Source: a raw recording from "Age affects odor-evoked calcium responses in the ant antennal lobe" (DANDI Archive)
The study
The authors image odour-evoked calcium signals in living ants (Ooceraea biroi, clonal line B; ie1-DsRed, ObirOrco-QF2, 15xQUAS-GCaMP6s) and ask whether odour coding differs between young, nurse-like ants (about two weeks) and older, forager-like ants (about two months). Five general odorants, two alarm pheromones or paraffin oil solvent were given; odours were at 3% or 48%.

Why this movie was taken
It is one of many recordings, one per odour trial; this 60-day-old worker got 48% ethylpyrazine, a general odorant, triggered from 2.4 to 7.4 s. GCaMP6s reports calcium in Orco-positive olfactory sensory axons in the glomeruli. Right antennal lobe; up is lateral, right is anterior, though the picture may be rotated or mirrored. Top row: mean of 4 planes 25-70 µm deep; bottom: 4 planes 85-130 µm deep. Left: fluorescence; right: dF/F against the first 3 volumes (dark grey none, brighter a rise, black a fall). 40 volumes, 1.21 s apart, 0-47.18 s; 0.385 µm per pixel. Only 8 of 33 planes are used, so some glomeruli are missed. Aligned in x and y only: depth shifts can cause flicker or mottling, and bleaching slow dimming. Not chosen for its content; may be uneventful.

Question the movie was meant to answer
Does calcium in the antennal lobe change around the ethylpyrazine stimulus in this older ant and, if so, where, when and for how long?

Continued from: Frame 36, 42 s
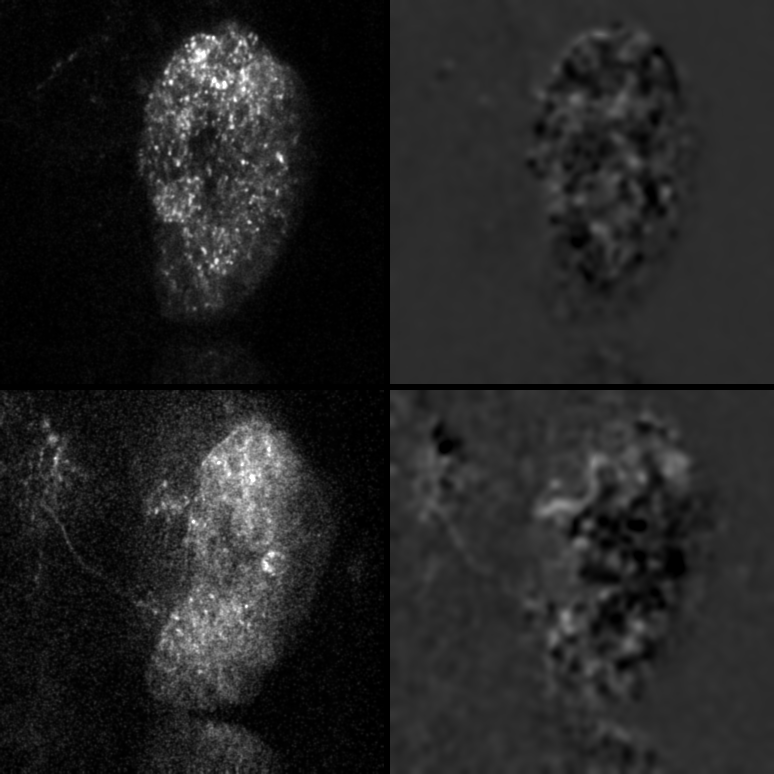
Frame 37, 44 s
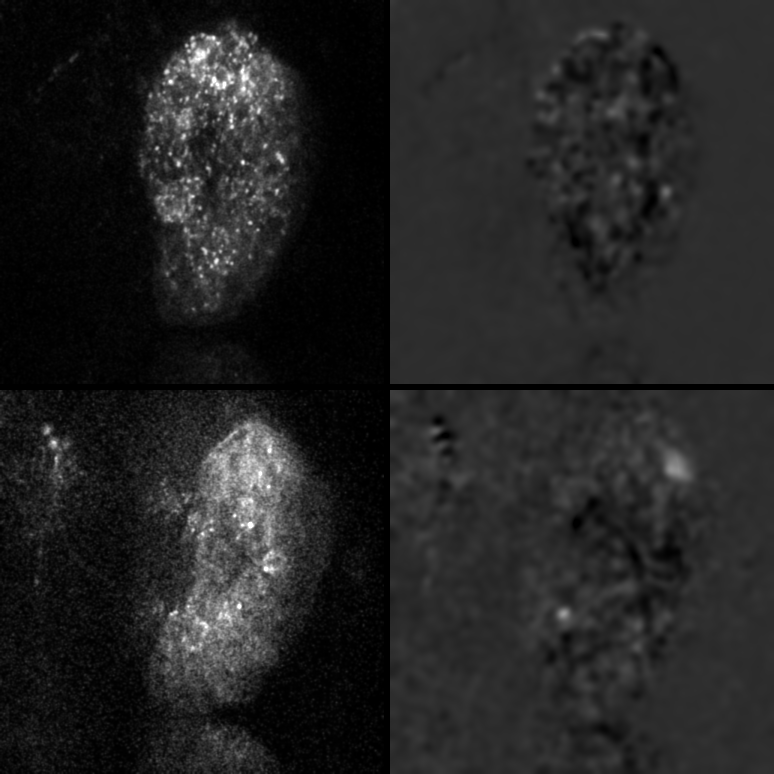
The deep antennal lobe springs back within one volume, undoing the shift of 42 s. The curved band of rise vanishes, the falls through the middle mostly lift, bright puncta reappear inside the lobe, and the cluster and fine process outside fade. Axons recovering from suppression would not make structures outside the lobe disappear, so returning tissue explains these changes together.

The candidate glomerulus becomes compact and bright again, back to about 47% above baseline, confirming that its dimming at 42 s was not calcium recovery. The neuropil just around it is only about 5% above baseline, so sustained calcium in one receptor class explains the patch better than movement alone. A small residual depth offset at the lobe's edge could still add to it. A plateau 36 s after ethylpyrazine ended is long for an odour response, though two other ants of this study show one to the same odorant.

A spot near the opposite flank, already present at 41 s, is punctum-sized and probably displaced neuropil. Shallow mottling weakens further, without a glomerulus-wide response.

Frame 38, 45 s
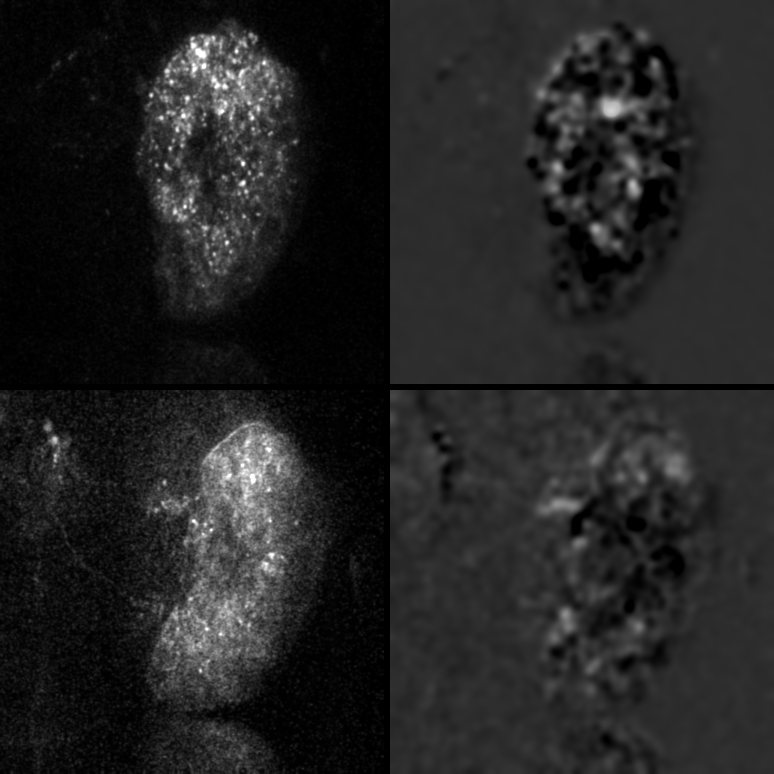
The whole antennal lobe shifts in depth again within one volume, now at both levels together, about 37 s after ethylpyrazine ended. In the shallow lobe, intense small rises appear among equally strong falls, while bright puncta rearrange and the thin process outside dims. Firing in one receptor class could explain the strongest rise, which was only faint at 44 s, but not the simultaneous falls and the loss of structures around it. The shallow quieting of 42-44 s was therefore only a pause in the movement.

The deep lobe partly repeats its 42 s shift: the puncta cluster returns beyond the border, a fine process becomes traceable toward the lobe, and many bright puncta inside fade. The candidate glomerulus again turns dimmer and more diffuse, now within a broader rise at that end of the lobe. An active glomerulus leaving focus and displaced neuropil would both dim this way, so the repeat does not show calcium recovery or settle the plateau's cause.

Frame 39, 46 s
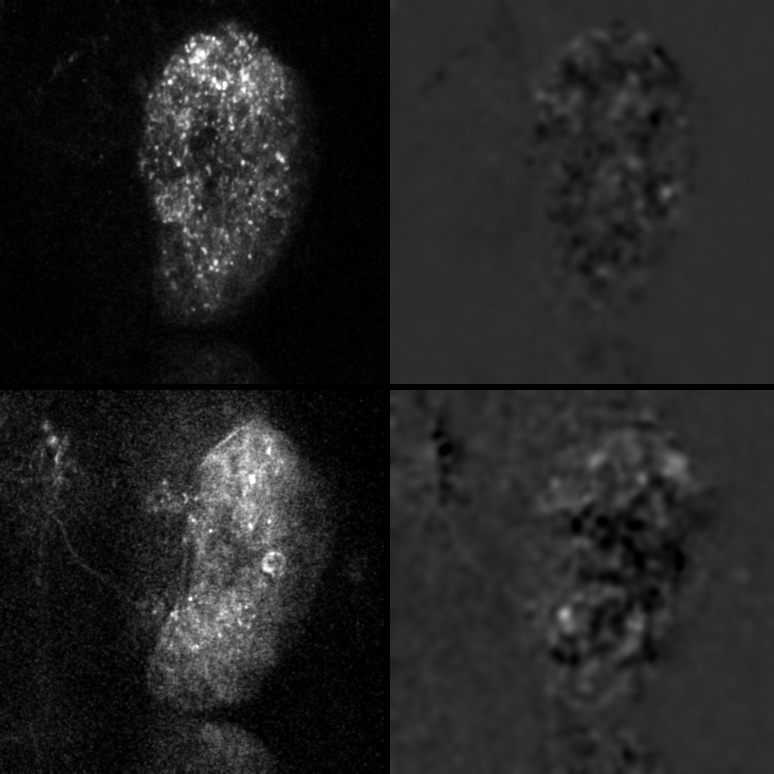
The shallow antennal lobe springs back toward its baseline depth within one volume, while the deep lobe stays displaced, about 39 s after ethylpyrazine ended. The intense shallow rises of 45 s, including the strongest, collapse together with the neighbouring falls. Calcium clearance could dim the rises, but not refill the falls, so no glomerulus needs to have fired.

In the deep lobe, the falls deepen into a band through the middle, with arcs of rise beyond it. The ring-like glomerular rim is crisp and the fine process runs unbroken to the lobe, so different neuropil is probably in the planes rather than suppressed axons. The two levels part ways perhaps because the tissue deforms, or because planes are scanned at different moments of a movement.

The candidate glomerulus is still raised, by about 33%, and somewhat more compact than at 45 s, despite this displacement. Its slow rise after the pulse and long plateau are most likely sustained calcium in one receptor class, with depth movement modulating the signal; no shallow glomerulus shows anything comparable.

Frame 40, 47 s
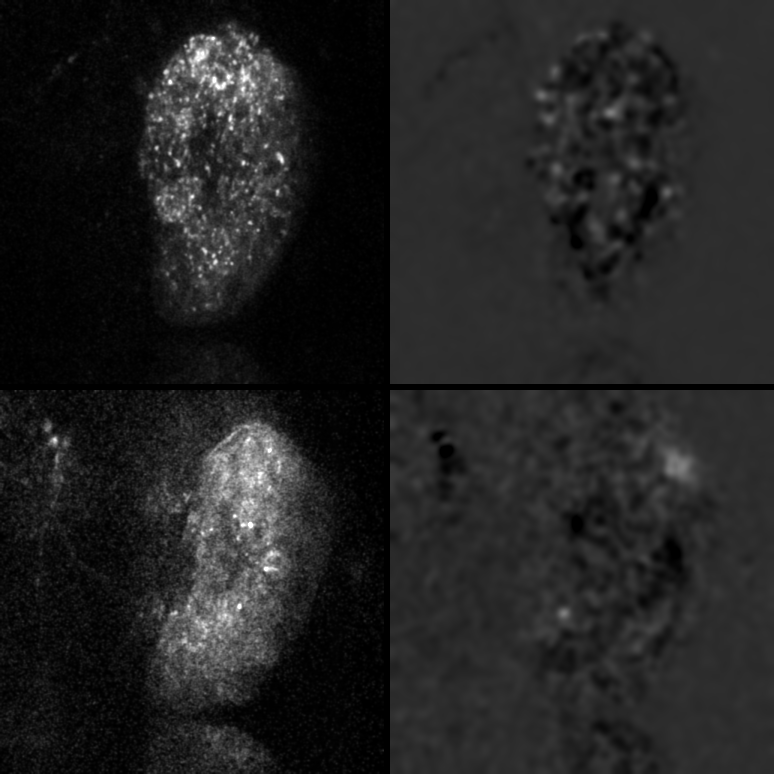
The deep antennal lobe springs back toward its baseline depth in this last volume, while the shallow lobe shifts again, almost 40 s after ethylpyrazine ended. At the deep level, the band of falls and the arcs of rise fade together, the fine process outside nearly vanishes, and the ring-like rim breaks up. Axons recovering from suppression would not cause those last two changes, so this again looks like returning tissue. In the shallow lobe, falls deepen along both flanks toward the tapered end, among small rises. The two levels have now swapped states, so the lobe does not move as one rigid block.

The candidate glomerulus stays compact and about 39% above baseline as the deep neuropil settles. Overall, one deep glomerulus probably answered ethylpyrazine late and kept its calcium raised to the end. The same odorant did this more strongly in two other ants of this study. A repeat trial on this ant gave only a weak rise of under 20% at the same place, so the response is either variable or partly out of the planes. The dark area on the same flank also persists, so a lasting local offset is not excluded, and responses outside the sampled planes could be missed.

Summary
Orco-positive sensory neurons carry odour signals from the antenna into glomeruli, where calcium entry drives transmitter release; GCaMP6s reports that calcium in their terminals. At 0-2 s the axons were at rest, with a stable basal signal full of puncta. No convincing glomerulus-wide rise appeared during the 2.4-7.4 s ethylpyrazine pulse. One compact patch, about 10 µm across, near the end of the deep lobe left baseline at about 10 s, reached 32% by 15 s, plateaued near 40-50% from 24 s and was still at 39% at 47 s. Mixed rises and falls came and went at both depths, most strongly in the shallow lobe at 39, 41 and 45 s and in the deep lobe at 42 and 45-46 s. At 42 s puncta inside the deep lobe faded as structures outside it appeared, and by 44 s this had reversed. Shifting tissue explains such paired changes better than waves of activation and suppression. The patch dipped with these deep shifts and recovered when they reversed.

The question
Probably yes, in one sampled glomerulus: calcium rises in the deep patch from about 10 s, some 7 s after the trigger, and does not recover by 47 s. Three comparisons support an odour response. In two other older ants ethylpyrazine lifts one deep glomerulus, from about 6 and 8 s, and keeps it high to the end. In this ant 3-hexanone raises a glomerulus at the same spot, within the pulse, so it can respond. A repeat ethylpyrazine trial on this ant shows a patch there too, but late and under 20%. Prolonged and offset responses are common in fly sensory axons (PMC5960692), though usually over within seconds. Confidence is moderate: the onset is late, the repeat is weak, depth movement began at about the same time, and no paraffin oil trial was compared. No shallow glomerulus responded. Glomeruli in the 25 unused planes could be missed, and one trial says nothing about age.

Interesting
1. The deep patch holds for over 30 s after a 5 s pulse and is compact again at 44 and 47 s, after the surrounding neuropil has shifted and returned. It may mean tonic firing to odorant that clears slowly from the sensilla. Confidence is moderate that it is activity, low on the cause; all 33 planes aligned in depth, paraffin oil trials, a calcium-insensitive reference and a measured odour time course would test it.

2. Some deep outlines look like rings with bright rims and darker cores (15 s). In the 3-hexanone trial on this ant one such ring rose more in its rim (about 25-30%) than in its core (about 10-25%), so it is probably a glomerulus whose Orco axons end mainly in the outer layer. Confidence is moderate; co-staining synapses and projection neurons would test it.

3. A fine, labelled process outside the deep lobe can be followed nearly to its border at 42 s, and is visible in other trials on this ant. It may be a sensory axon taking an unusual route, or another cell expressing the reporter. Confidence is high that it exists, low on identity; sparse labelling and tracing in fixed brains would test it.

